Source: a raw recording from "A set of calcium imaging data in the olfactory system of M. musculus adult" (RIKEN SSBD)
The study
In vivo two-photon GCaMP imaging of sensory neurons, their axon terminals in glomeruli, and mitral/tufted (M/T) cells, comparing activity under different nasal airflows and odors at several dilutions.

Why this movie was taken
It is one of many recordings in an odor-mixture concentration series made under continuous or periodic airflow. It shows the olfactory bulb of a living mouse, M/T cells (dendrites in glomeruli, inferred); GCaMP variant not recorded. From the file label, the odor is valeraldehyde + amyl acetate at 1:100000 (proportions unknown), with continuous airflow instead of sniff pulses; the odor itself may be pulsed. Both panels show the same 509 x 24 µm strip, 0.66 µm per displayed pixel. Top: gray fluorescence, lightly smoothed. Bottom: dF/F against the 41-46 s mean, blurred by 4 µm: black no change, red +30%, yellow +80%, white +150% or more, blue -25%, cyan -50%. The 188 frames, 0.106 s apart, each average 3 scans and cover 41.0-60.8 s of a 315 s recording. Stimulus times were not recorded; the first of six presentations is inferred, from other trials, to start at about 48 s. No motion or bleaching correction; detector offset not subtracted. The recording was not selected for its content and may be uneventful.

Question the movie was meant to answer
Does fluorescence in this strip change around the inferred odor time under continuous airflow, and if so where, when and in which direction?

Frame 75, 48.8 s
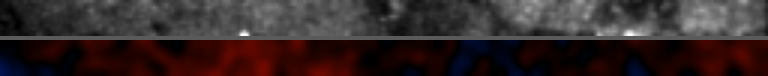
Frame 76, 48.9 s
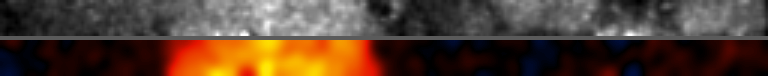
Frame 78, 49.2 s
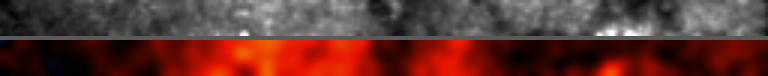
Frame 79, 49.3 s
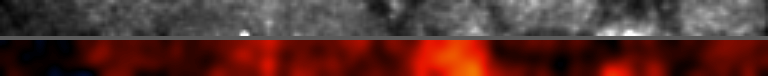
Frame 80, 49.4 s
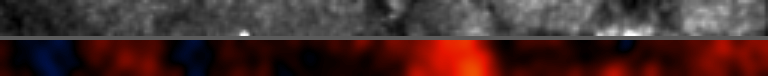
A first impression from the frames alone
Two-cycle bursting 0.65 s apart under steady airflow, with a weak third rise on schedule. Seen: the first domain jumps at 48.9 s and again at 49.6 s, then rises only about 8% at 50.2-50.3 s. The second domain follows the first two but not the third. No comparable rhythm is visible before the odor, although airflow is labelled continuous. The notes report nearly the same interval in the sister recordings. Inference: residual breathing-linked airflow or pulsed odor may pace the bursts, becoming effective only when odor adds drive. Intrinsic external tufted cell bursting is less likely if the interval truly repeats across recordings.

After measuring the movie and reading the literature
Two odor bursts, 0.65 s apart, without sniffs
In 2 of 2 recordings under air labelled as steady, one odor presentation made olfactory bulb output cells brighten in two separate bursts about two-thirds of a second apart, close to the artificial sniff interval, with no such rhythm before or after; whether the odor itself came in two pulses is not recorded and is the likeliest cause.

Mitral and tufted cells usually follow sniffing because air moves odor, and pressure, across the nose in pulses. Here the air is labelled continuous, yet the odor response comes in two bursts. What causes them could not be tested: no valve log, breathing trace, sensory-axon recording or further presentation is available.

The bursts themselves are seen. The first domain rises to +139% at 48.99 s, falls to baseline, and rises to +107% at 49.66 s; the second follows about 0.2 s later each time. Two humps appear in 16 of 16 responding bins here and 14 of 16 in the other continuous movie, though bins within a domain are not independent. Frame repeats, saturation, motion and three-scan averaging do not explain them. The claimed third rise, +19% at 50.2 s, falls where a third burst would be due, but spontaneous events reach +25%, so it is marginal.

The pattern repeats in 2 of 2 continuous movies, one presentation each, same strip. The interval between half-rises is 0.64 and 0.62 s, against 0.64 s with periodic air. Neither continuous movie has this rhythm in the two responding domains before or after odor.

The left edge of the strip is a useful internal control. In the periodic movie it swings strongly with every artificial sniff; in both continuous movies it is flat before odor. During odor its modulation is about one-seventh of the periodic value, and a ripple of a quarter of the pump's size would usually have been noticed. But in later odor windows it reaches the 95th-97th percentile of its noise, with a lag pattern like the periodic one. Residual airflow, the first reader's first suggestion, is therefore less likely but not excluded (20%).

Two other readings remain. Two odor pulses (48%) fit a shared interval, matching that under periodic air, steady delays between domains and the same map in both bursts. A circuit splitting one odor step (25%) is not excluded: contrary to the first reader, a circuit time constant would also repeat. The relative burst sizes reverse between files, which fixed pulses would not predict, but the mixtures differ.

The likely source, Iwata et al. 2017, is cited by papers I opened but was not readable; its Figure 7 or S7 may plot these traces. The nearest paper I opened reports that continuous clean airflow induces no slow bulb rhythm in rats (PMC3027679), without odor in the continuous flow. What is left as new is the two-burst odor response itself, and it would become trivial if a valve log showed two pulses.

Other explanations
1. Circuit-generated second burst (tufted-cell bursting, or inhibition then rebound) during one odor step of about 1.2 s: about 25%. For: no rhythm outside odor; burst sizes and decay differ between files. Against: separate domains share one interval, which equals the periodic-file interval; only two bursts. A repeatable interval does not by itself exclude this, because a circuit time constant also repeats.
2. Residual pump- or breathing-linked airflow: about 20%. Against: region L0 (x 30-80), which swings 0.437 with each sniff in the periodic file, shows only 0.025 and 0.023 pre-odor in the continuous files; in the odor window it is 0.053 and 0.056, while a ripple of 0.10 or more would usually have exceeded this (97%). For: later odor windows reach 0.073-0.074 (95th-97th percentile), and L0 against D1 has a lag pattern resembling the periodic file (main 0.5 to -0.59, file 21 0.25 to -0.72, periodic 0.4 to -0.58 at lags 0-3), so a ripple up to about a quarter of the pump's is not excluded.
3. ON then OFF response: about 5%. Against: same map and similar size in both bursts.
4. Motion, focus, display or splicing: under 2%.

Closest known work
Nearest opened: PMC3027679 (opened): in double-cannulated anesthetized rats, continuous deodorized nasal airflow induced no slow field-potential rhythm. Same: flat baseline under steady air. Differs: continuous flow was tested without odor. It also cites Sobel and Tank 1993 (not opened) for continuous mitral firing under continuous flow. Left as new: only the two-burst odor response under air labelled steady, seen in 2 of 2 movies, cause unknown.
PMC13330860 (opened): human bulb theta (2-8 Hz) aligned by single sniffs. Differs: humans, field potentials, faster, sniff-started.
PMC6597857 (opened): inhalation-linked dynamics of mouse bulb cell types under artificial inhalation. Differs: passages read do not treat steady flow.
PMC7378796 (opened): sniff-locking and brain state in mouse bulb; cites Iwata 2017. Differs: no steady-flow odor test in passages read.
PMC8127944 (opened): mitral/tufted glomerular signals follow odor fluctuations in plumes, which fits the pulsed-odor reading. Differs: plume stimulus.
PMC8982644 and PMC5179112 (abstracts only): intrinsic mitral bursting in slices; respiration gating of sensory input responses.

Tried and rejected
Splicing, saturation, motion: rejected. Excerpting: only one of six presentations is visible, and the files are 20 s excerpts, so variability between presentations is untested. Averaging: each frame is the mean of 3 scans (0.106 s), which blurs timing but cannot split one burst into two 0.64 s apart. Projection: none, a single strip; the bottom panel's color scale was not used for measurement, the gray panel was.
Hidden rhythm: D1, D2 and L0 autocorrelation at 0.63 s is -0.29 to 0.06 in continuous files against 0.70-0.91 in periodic. D5 alone gave a pre-odor bump at 1.42 Hz in main (shuffle p 0.006, one of many tests). Step 1 claim that every responding patch has two humps was narrowed: 2 of 16 bins fail in file 21. My first statement that flow was steady during odor was weakened by a check. ON/OFF: disfavored by map similarity. Files 19 and 22: unavailable.

